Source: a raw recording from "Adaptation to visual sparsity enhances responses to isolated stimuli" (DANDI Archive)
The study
The authors use two-photon imaging of genetically targeted neurons in the optic lobe of living, head-fixed Drosophila viewing light and dark patterns, to ask whether motion-vision circuits adapt to stimulus sparsity, that is, whether contrast changes are rare and isolated or dense.

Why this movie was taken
It is one of many recordings of ON- and OFF-pathway cells; nobody chose it for what it shows. It films Mi1 neurons (ON-pathway medulla cells) in a 2-7-day-old female (genotype listed as +;UASGC6f;R19F01) expressing GCaMP6f, brighter with more calcium. One optical plane. Top: fluorescence. Bottom: change from each pixel's median in this clip (grey none, white brighter, black dimmer). This is the first minute of 10 min: 168 frames, each averaging 3 raw frames, about 0.36 s apart; the rate is inferred, so times are approximate. Background was subtracted and the image smoothed and enlarged. Large alignment jumps were undone in 27 raw frames; remaining whole-image jumps are not neural activity, and paired black and white edges may be tissue motion. Speckle is photon noise; faint stripes may be stray stimulus light. Bleaching was not corrected. Stimulus identity and times, spatial scale and orientation are not recorded.

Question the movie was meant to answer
How does calcium in Mi1 neurons change while the fly views visual stimuli, and does the response depend on stimulus sparsity?

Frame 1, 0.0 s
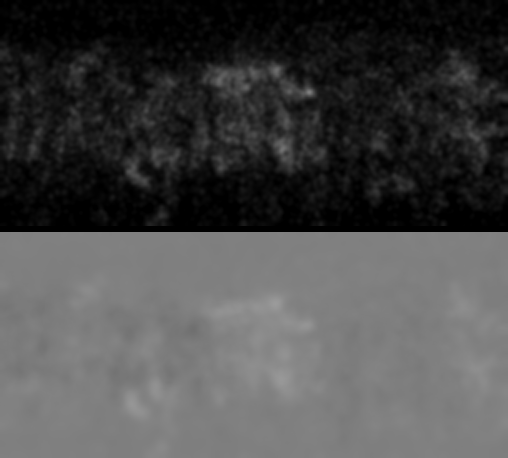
Mi1 neurons relay brightness increases through the medulla, with one cell per column, so neighbouring cells sample neighbouring points of the fly's visual field. From other work, photoreceptors signal to L1, whose glutamate inhibits Mi1. Light hyperpolarizes L1 and releases that inhibition, so Mi1 depolarizes, calcium enters its arbors, and it excites T4 direction-selective dendrites with acetylcholine. L1 is not the whole story: GABA receptors also contribute to this ON response (PMC6845231). Each Mi1 arborizes mainly in layers M1, M5 and M9-10. Because contrast adaptation could rescale this relay, the experiment asks whether Mi1 responds more strongly to rare, isolated contrast changes than to dense ones.

Here GCaMP6f fills a band of neuropil crossed by faint column-like streaks, with brighter patches along its two margins that are probably the outer and inner terminal layers; which is which is not recorded. Calcium appears modestly and unevenly raised: a central group of columns lies above its clip median at both margins, as do a small arbor patch beside it and weaker patches at one end of the band, while some tissue between them is slightly below. That both margins are raised in the same columns suits activity spreading through whole cells. Still, one frame cannot separate a visual response from spontaneous activity, and unbleached indicator or a slight tissue shift could contribute.

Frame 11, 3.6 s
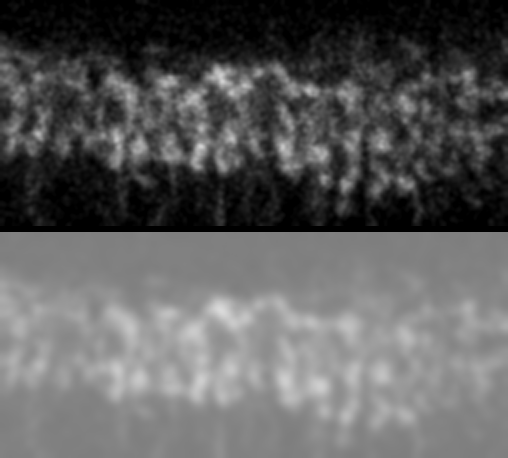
Mi1 neurons go from scattered, column-sized calcium signals to a nearly synchronous rise across the band. At 1.4 s one central column lights up within a single frame, at both margins and along its connecting neurite, then ebbs slowly; by 2.5-2.8 s another column several columns away has brightened while the first is still partly raised. Calcium thus seems to fill one cell's arbors without spreading to its neighbours, as expected if each cell reads its own point in visual space.

Between 2.8 and 3.6 s every column rises, and all of them peak together. The surrounding tissue stays dark, which argues against uniform stray light. A focus change is an unlikely cause, because a second Mi1 fly, also filmed from the start of its recording, rises in the very same frame. Probably a widespread brightness increase released many cells from L1 inhibition together, but without stimulus times this says nothing yet about sparsity.

Thin neurites now show beyond one margin. If they are axons heading for M9-10, the margins are probably M1 and M5, rather than the outer and inner terminal layers I suggested; they could instead be cell-body fibres.

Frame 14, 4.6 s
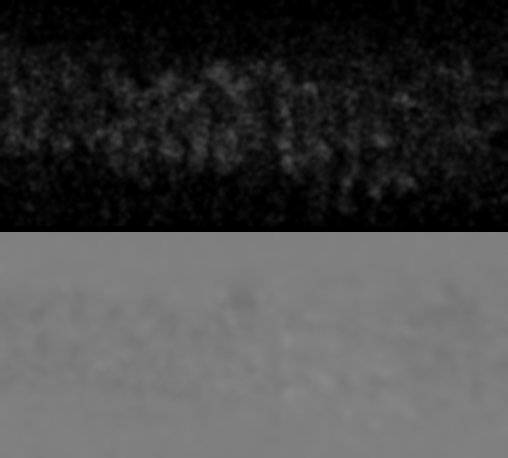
Mi1 neurons return to their resting calcium level together, ending the widespread rise as a transient. About 40% of the excess GCaMP6f signal is gone by 3.9 s, about 70% by 4.3 s and 90% by 4.6 s, a smooth decay with a time constant near half a second. Both margins dim in step and the neurites beyond the band fade into the noise, so calcium probably falls throughout each cell. The arbors stay in place as they dim, step by step, which makes a brief focus jump less likely.

Probably depolarization ended and pumps and exchangers cleared the calcium. Light dimming, which would restore L1's glutamatergic inhibition, could do this, but so could steady light, because in other work Mi1 calcium sags to a lower plateau within 2 s of a light step (PMC6845231), and feedback from GABAergic C2 cells reduces the peak (PMC13211874). Indicator kinetics also stretch the fall, so voltage probably recovered sooner. A small patch at one margin dips slightly below median, but it lay beside a brighter patch at 4.3 s, so slight tissue motion could explain it.

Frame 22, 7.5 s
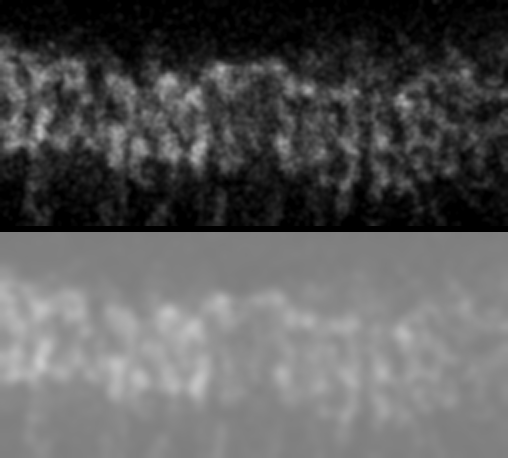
Mi1 neurons pass through two more widespread calcium transients, so the earlier one was part of a series. Almost all columns rest at 5.0 s, jump to a peak in the next frame at 5.3 s, settle again by 6.4-6.7 s and peak once more at 7.5 s. With the 3.6 s event, this gives high points roughly 2 s apart. Such repetition suits a recurring brightness increase that releases many Mi1 cells from L1 inhibition. A second Mi1 fly peaks in the same three frames of its own recording, so a shared stimulus timetable is far likelier than an internally generated rhythm. Each recovery shows that calcium is cleared between events.

The third rise is uneven in size but not in timing: columns at one end reach nearly twice the level of those at the other at 7.5 s, yet all pass half their peak within a few hundredths of a second of one another. The strong columns therefore probably have stronger input, denser labelling or a better focal position, rather than earlier light.

A central column dips slightly below its median between rises, now along much of its length. Its persistence without a bright partner weakens my tissue-motion explanation; local dimming or inhibition is possible. Unequal peaks alone cannot demonstrate adaptation.

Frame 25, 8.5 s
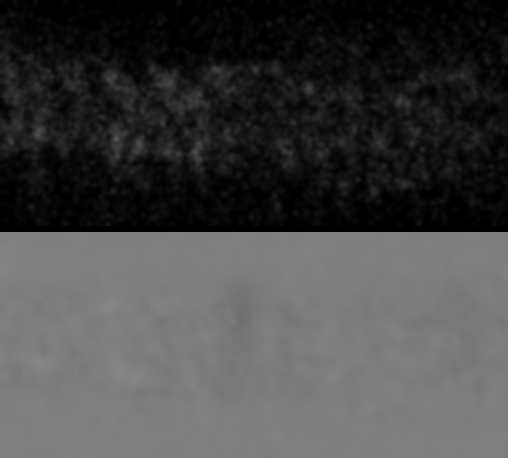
Mi1 neurons clear their third widespread calcium rise in about a second, resetting the relay again. Over a third of the excess GCaMP6f signal is gone by 7.8 s, about two thirds by 8.2 s, and nearly all columns sit at or just below their clip medians by 8.5 s. The columns that rose most still hold a faint excess at 8.2 s, as expected if every cell clears calcium at a similar rate from a different peak; the fraction lost is indeed much the same along the band. Neurites beyond the margin fade too, so the recovery probably spans whole cells.

The central column falls below its median by 8.2 s, while neighbours are still above theirs, and by 8.5 s it is dim along most of its length; a weaker dip appears toward the less responsive end. I suggested local dimming or inhibition, but a column often active elsewhere in the clip would have a raised median and look dim merely at rest. Bleaching is an unlikely cause this early.

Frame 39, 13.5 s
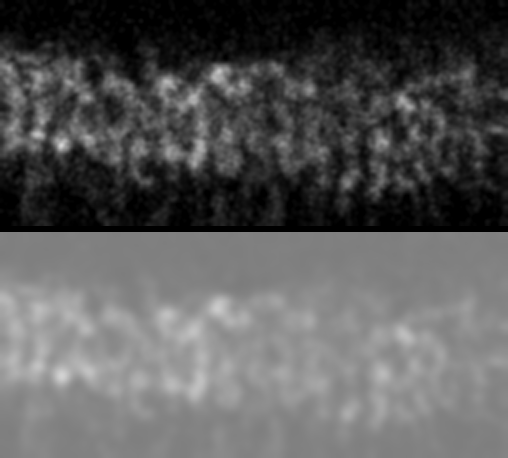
Mi1 neurons go through three more widespread calcium transients, peaking at 9.6, 11.4-11.7 and 13.5 s and back near rest at 11.0 and 12.8 s. With the earlier rises this makes a regular series every 2 s, which favours a repeating full-field or large-area brightness change over irregular spontaneous activity; a second Mi1 fly peaks in the same frames. The three peaks are equal within about a tenth, so there is no sign of the relay weakening with repetition, though sampling could miss true peaks.

One column with a bright connecting neurite stands out each time, while the brightest arbors elsewhere change, so input or gain probably differs between columns and cycles. At 12.8 s many columns fall slightly below their medians, probably a deeper rest between rises.

The central column is weak at 9.2 s, on the rising flank, but joins in at each peak, so it is not persistently inhibited.

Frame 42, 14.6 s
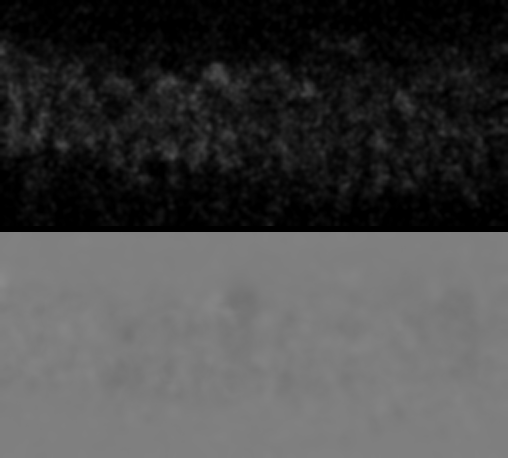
Mi1 neurons clear another widespread calcium rise within about a second, so the relay again recovers fully before the next cycle is due. Most columns have lost about a third of their excess GCaMP6f signal by 13.8 s, two thirds by 14.2 s, and sit at or slightly below their medians at 14.6 s. The neurites beyond the band fade as well. The recovery follows the same half-second time constant as after earlier rises, so clearance does not appear to be slowing with repetition.

A few arbor patches toward the less responsive end stay nearly as bright at 13.8 s while most others have dropped, then dim by 14.2 s. This slightly weakens my suggestion that all cells clear calcium at a similar rate; their input probably lasted longer or came later, though noise could contribute. The central column, clearly raised at 13.5 s, dips below its median at one margin by 14.2 s, ahead of its neighbours. That fits a raised clip median or an earlier-ending response.

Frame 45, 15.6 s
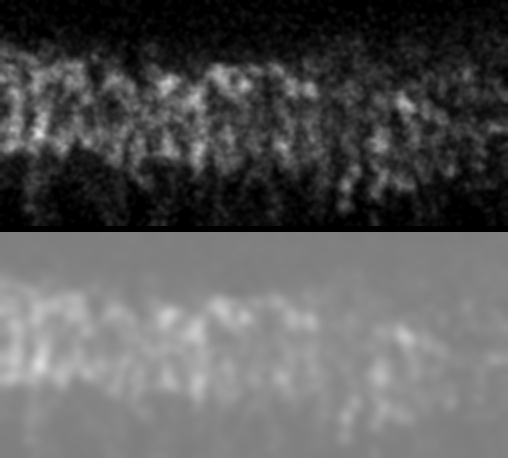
Mi1 neurons reach their deepest rest of this cycle at 14.9 s, many columns slightly below their medians, then load calcium again on schedule, about 2 s after the 13.5 s rise. Nearly all columns are up at 15.3 s, and their excess over rest nearly doubles by 15.6 s. Probably another large-area brightening has released them from L1 inhibition; the two-step climb could reflect continuing calcium entry or simply GCaMP6f's slow rise. Neurites beyond the margin already show at 15.3 s, so calcium rises there and in the arbors within the same frame.

The central column is still near its median at 15.3 s, when several neighbours are clearly raised, and catches up by 15.6 s. Dipping early and rising late fits a raised clip median better than the earlier-ending response I offered, though a delayed, shorter input remains possible. Columns toward the less responsive end again respond patchily, probably through weaker local input, sparser labelling or a less favourable focal plane.

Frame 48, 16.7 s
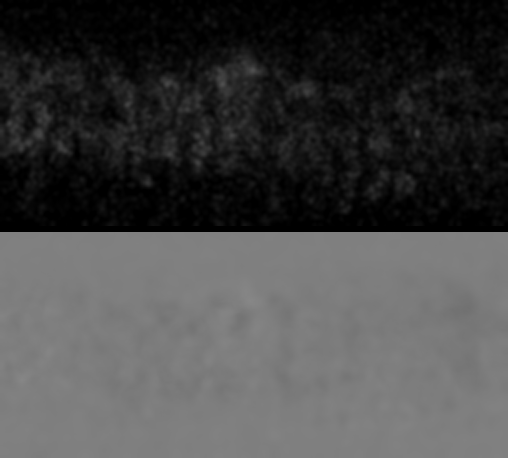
Mi1 neurons clear this calcium rise on the same schedule as before, giving another complete recovery within about a second. Over 40% of the excess GCaMP6f signal is gone by 16.0 s and over 70% by 16.3 s. By 16.7 s most columns lie at or slightly below their medians, and the neurites beyond the band have faded too. Probably the excitatory drive has ended, through light dimming or the cells' own response decay, and calcium extrusion is outlasting it.

Arbor patches toward the less responsive end now dim nearly in step with the rest, so the late patches at 13.8 s were not fixed slow-clearing cells; input varying between cycles, or noise, is likelier. At the far end, tissue that barely exceeded its median at 15.6 s falls below it by 16.7 s, so its small rise partly reflects a raised reference.

One central column, brightest at one margin, does not return to its former rest: at 16.7 s it glows well above its neighbours, which it barely exceeded in the earlier pauses. Local calcium could be persisting there. The band shifted slightly at 16.0-16.3 s, so a small focus change is the alternative.

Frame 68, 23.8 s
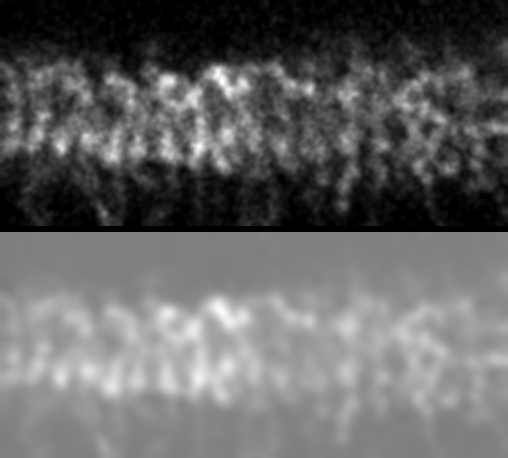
Mi1 neurons break their rhythm, rest for about six seconds, then load calcium across the whole band. At the roughly 2 s spacing seen before, rises were due near 17.6, 19.6 and 21.6 s, yet most columns stay at or below their medians from 17.8 to 22.7 s. A second Mi1 fly pauses at the same time, so probably the repeating brightness change stopped rather than the cells tiring.

One patch at the less responsive end brightens from about 20.9 s and spreads through much of the band's depth by 22.7 s, while the tissue drifts slightly, so local input or a focus shift came first. The main rise then starts in a central group of columns at 23.1 s and spreads both ways: at 23.4 s the centre is about twice as bright as the ends, and by 23.8 s nearly every column is strongly raised, with sharp arbors and neurites. Light may have reached the central receptive fields first, or those cells have lower thresholds. Stronger drive or recovery from adaptation could both explain the large size.

Columns dimmest during the rest are among the brightest now, supporting raised medians over inhibition. The central column I called possible residual calcium stays raised throughout, far too long for slow clearance. It was not raised in the earlier pauses, so sustained local drive or a lasting focus change is likelier than a fixed bright baseline.

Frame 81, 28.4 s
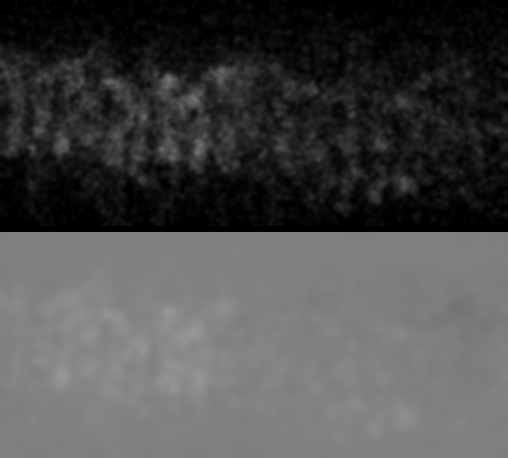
Mi1 neurons hold calcium high for at least three seconds, far longer than the earlier transients, then clear it. The plateau is two peaks rather than one: the band crests at 24.1-24.5 s, sags at 25.2 s, and crests again, higher, at 26.3-26.6 s. Probably two brightenings followed one another before calcium could clear. A second Mi1 fly shows the same double rise with its larger peak in the same frame, so the stimulus is a likelier cause of this duration than a change in this fly's internal state.

The end I called less responsive now nearly matches the rest, so sparse labelling is an unlikely reason for its earlier weakness. It sags between the peaks and recovers by 26.3 s. The outermost columns opposite fall to nearly half between 24.8 and 25.9 s while columns beside them brighten, then recover by 26.6 s, so each part of the row follows its own time course. The band shifts slightly at 25.6-26.3 s, which could change which arbors are in focus.

More than half of the excess is gone between 27.0 and 27.7 s. By 28.4 s the less responsive end sits near its median while the opposite half keeps a faint excess, so drive ended later there or clearance is slower. The decay is somewhat slower than after brief rises, with a time constant near 0.7 s against 0.5 s.

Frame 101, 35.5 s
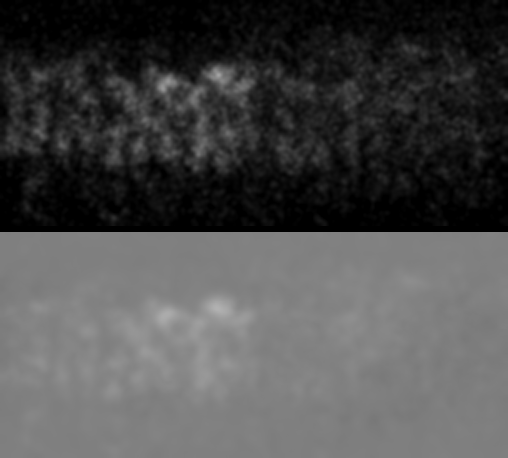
Mi1 neurons finish clearing calcium, rest for about four seconds, then load it again in a sequence that seems to cross the columns. Most columns fall below their clip medians by 29.5 s and stay there through 33.0 s, without the earlier 2 s rhythm. From about 32.7 s arbors near the less responsive end brighten at one margin. By 34.4 s that patch has weakened and faint patches appear nearer the centre, then by 35.5 s the central columns and the opposite half rise strongly while the first end stays only slightly raised.

This order resembles the onset between 21.3 and 23.8 s, about 12 s earlier. The band is again slightly displaced while the end patch is lit, so a focus change could contribute. But a second Mi1 fly lights isolated columns in these same seconds without a comparable shift, which favours weak local input. Because neighbouring columns sample neighbouring points in space, separate local brightenings, or a bright edge or pattern approaching across the eye, could release them from L1 inhibition in turn; unequal thresholds could also contribute. The repeat favours stimulus control, but neither onset identifies sparse or dense stimulation.

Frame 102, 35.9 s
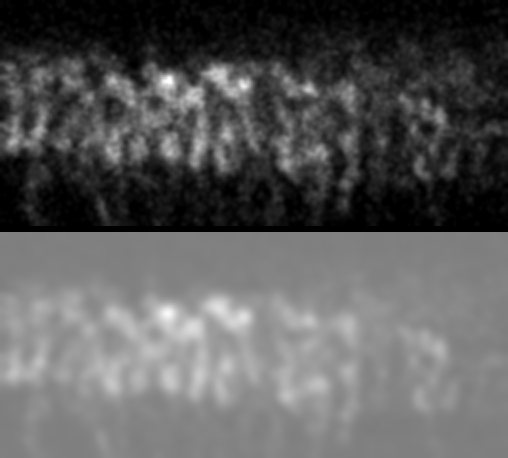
Mi1 neurons recruit nearly the whole band within one frame, about 0.36 s after mainly the central columns and the opposite half had been raised. GCaMP6f signal roughly doubles in many central columns, and the less responsive end, barely above median at 35.5 s, now has clearly raised arbors at both margins, though it still lags the rest. Bright arbors at the two margins are joined by straight neurites with dim gaps between columns, so calcium probably rises throughout individual cells, most likely as L1 inhibition is lifted over a large area. As at 23.1-23.8 s, the centre leads and both ends follow within a few tenths of a second. A second Mi1 fly also loads calcium within about half a second of this, supporting a timed stimulus.

I suggested an edge crossing the columns, but the less responsive end was active at 33.0 s, faded and now rises again, which a single passage does not explain. The band hardly moves between 35.5 and 35.9 s, so motion is unlikely to have made this jump.

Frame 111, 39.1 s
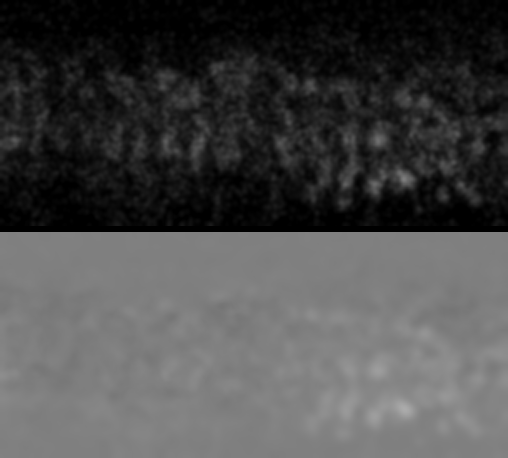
Mi1 neurons pass a calcium peak from one end of the band to the other, then clear it in the same order. Most columns share a first crest near 36.6 s, strongest opposite the less responsive end. A second peak then travels: the next columns along crest at 37.3 s, central columns at 37.6 s and the less responsive end at 38.0 s, after that end had sagged to half its first crest. By then the first columns have lost more than half of their excess; by 39.1 s they sit at or slightly below median, while the last end keeps a faint residue.

A bright pattern crossing neighbouring receptive fields could release columns from L1 inhibition in turn. A second Mi1 fly shows a peak crossing its row in the same second, which strongly favours a moving stimulus over tissue motion. The direction is opposite to the apparent 33.0-35.5 s onset, so a single pass cannot explain both. The tissue does shift, mostly from 38.3 s, but equally along the whole band, so tilting through focus does not account for the order; it may have revealed arbors at the less responsive end's margin. The overall fall by 39.1 s probably reflects ended drive and calcium extrusion.

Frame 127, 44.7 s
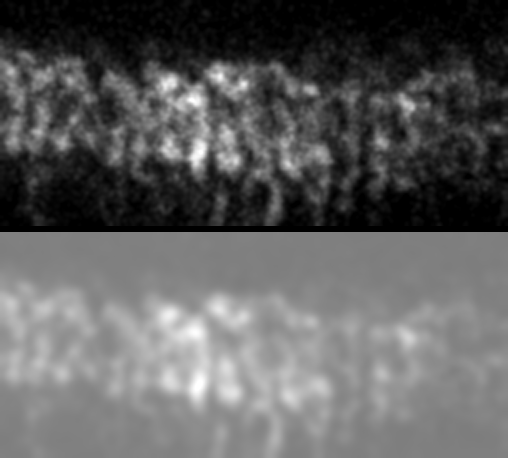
Mi1 neurons finish clearing calcium by about 40 s, rest for roughly three seconds, then load it again across the band. The residue at the less responsive end is mostly gone by 40.1 s, while the outermost columns opposite briefly glow alone at 39.4-39.8 s; nearly all columns then lie below their clip medians from 40.8 to 43.0 s. Those same outermost columns brighten first, faintly at 43.0 s and through the band's depth at 43.3 s, then dim by 44.0 s. At 44.4 s the half opposite the less responsive end rises together, while that end is still close to rest. By 44.7 s the rise is widespread, strongest in central columns and weakest at the less responsive end, with neurites filled too.

At 21.3 and 33.0 s the less responsive end led instead. Fixed threshold differences alone would not reverse the order, so input probably reached the columns in a different spatial sequence, perhaps a pattern moving the other way; separate local brightenings remain possible.

This rise follows the last by about 9 s, against about 12 s before, so the stimulus is not on a strict cycle. A second Mi1 fly rises in the same frame, so the irregular spacing belongs to the timetable.

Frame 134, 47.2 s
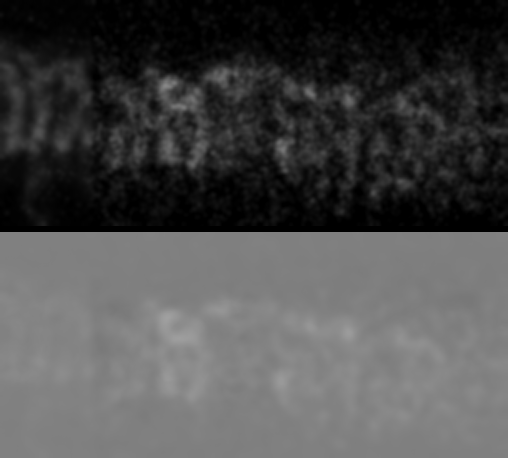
Mi1 neurons pass a calcium peak along the row of columns, from central cells at 44.7 s through their neighbours at 45.1-45.4 s to the far margin of the less responsive end at 45.8 s, which becomes the brightest tissue as central columns fade. That end's weakness at 44.7 s was therefore mainly lateness, not weak input as I implied. The peak moves steadily, covering about half of the imaged row per second. The order matches 36.2-38.0 s, and a second Mi1 fly shows a peak crossing its row over the same second, supporting a bright pattern crossing neighbouring receptive fields and lifting L1 inhibition in turn.

A smaller second rise follows: columns on the opposite side of centre and some central ones brighten again at 46.1-46.5 s, while the less responsive end keeps dimming. One central group barely joins. By 47.2 s most excess is gone. Probably this is new local brightening, because the second fly also shows a late, smaller rise then.

From 45.4 s the outermost columns opposite appear unnaturally smooth, because missing borders were filled with the clip mean, so their steady level says nothing about calcium.

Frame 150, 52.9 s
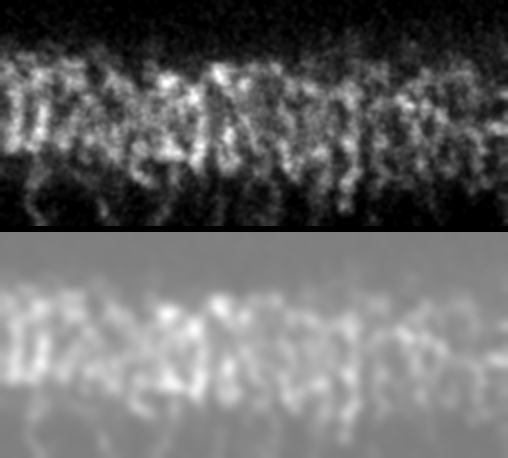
Mi1 neurons clear the remaining calcium by 48.3 s, rest for about three seconds, then load it across the whole band by 52.9 s. During the rest most columns lie below their clip medians, and the real texture returning to the outermost columns opposite the less responsive end shows that they are resting too.

The next rise starts in separated places. A patch at the less responsive end brightens first, from about 51.1 s, as before the 23.8 and 35.5 s rises. At 51.8 s a group of columns on the opposite side of centre, clearest in a curled arbor at one margin, is raised as well, while many columns between them are still at or below median. A single edge sweeping from one end does not easily explain this; several bright elements probably lift L1 inhibition at separate points, or columns differ in threshold. The curled arbor stays in place at 52.9 s, arguing against motion there.

By then neurites beyond the margin have filled, so calcium has probably risen through whole cells. This rise follows the 44.7 s one by about 8 s, so spacing remains irregular.

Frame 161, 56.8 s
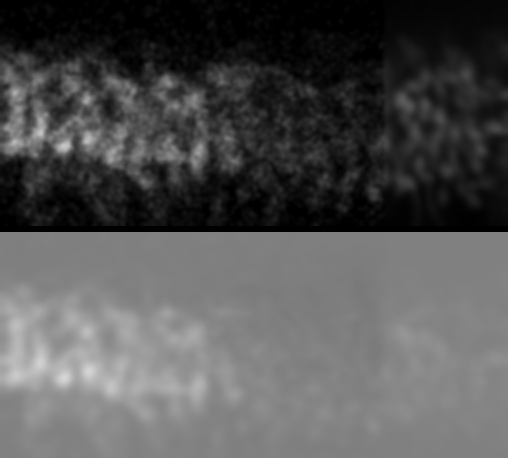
Mi1 neurons hold the widespread calcium rise to 54.0 s and partly clear it by 54.3 s. A second peak then travels along the row of columns. The less responsive end becomes the brightest tissue at 54.7 s as the centre fades; central columns peak around 55.4-55.7 s; and the opposite half is strongest at 56.1 s, bordered by dim central columns only a column or so away. By 56.8 s that half is clearing too, while the centre is near its median.

This reverses the 36.2-38.0 and 44.7-45.8 s order, as expected if a bright pattern crosses the receptive fields the other way, lifting L1 inhibition in turn. It crosses at the same speed as at 44.7-45.8 s, about half of the imaged row per second, and a second Mi1 fly shows its own reversed sweep in the same seconds. Arbors keep their positions while brightening, so focus shift is not the cause. The outermost opposite columns are already bright at 55.4 s, ahead of neighbours, because they never fully cleared the first rise and began climbing again at 55.0 s, so they may receive extra local input. Clip-mean fill hides calcium at the less responsive end by 56.8 s.

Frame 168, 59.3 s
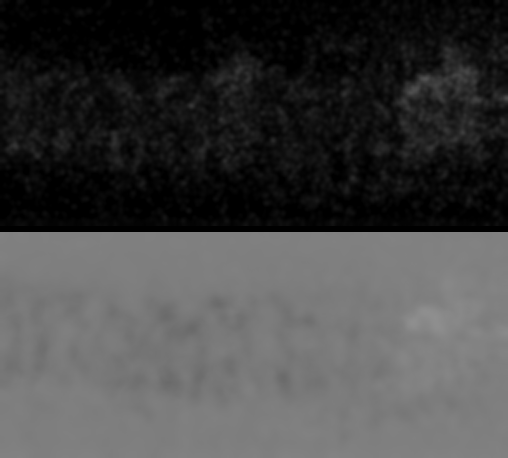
Mi1 neurons in the half opposite the less responsive end clear their late calcium peak, returning most of the relay to rest. About three quarters of the excess GCaMP6f signal they held at 56.1 s is gone by 57.2 s. At 57.5 s columns nearer the centre are close to their medians while the outermost still hold an excess, so recovery finishes outward, in the order in which the peak travelled. By 58.2 s nearly all lie at or below median and the neurites have faded, as expected if drive has ended and calcium is extruded.

The less responsive end, showing real texture again by 57.5 s, was near its median; a patch there then brightens from about 58.2 to 59.3 s while other columns rest. A similar patch preceded the 23.8, 35.5 and 52.9 s rises, so local input may be starting the next one. But it is hazy, rounded and without filled neurites, and the band drifts slightly as it grows, so slow movement through focus is a serious alternative. The central column remains brighter than its neighbours, as in every pause since 16.7 s but not in the pauses before. A fixed bright baseline does not explain that; sustained local drive or a lasting change of focus could. Sparsity remains untested without stimulus records.

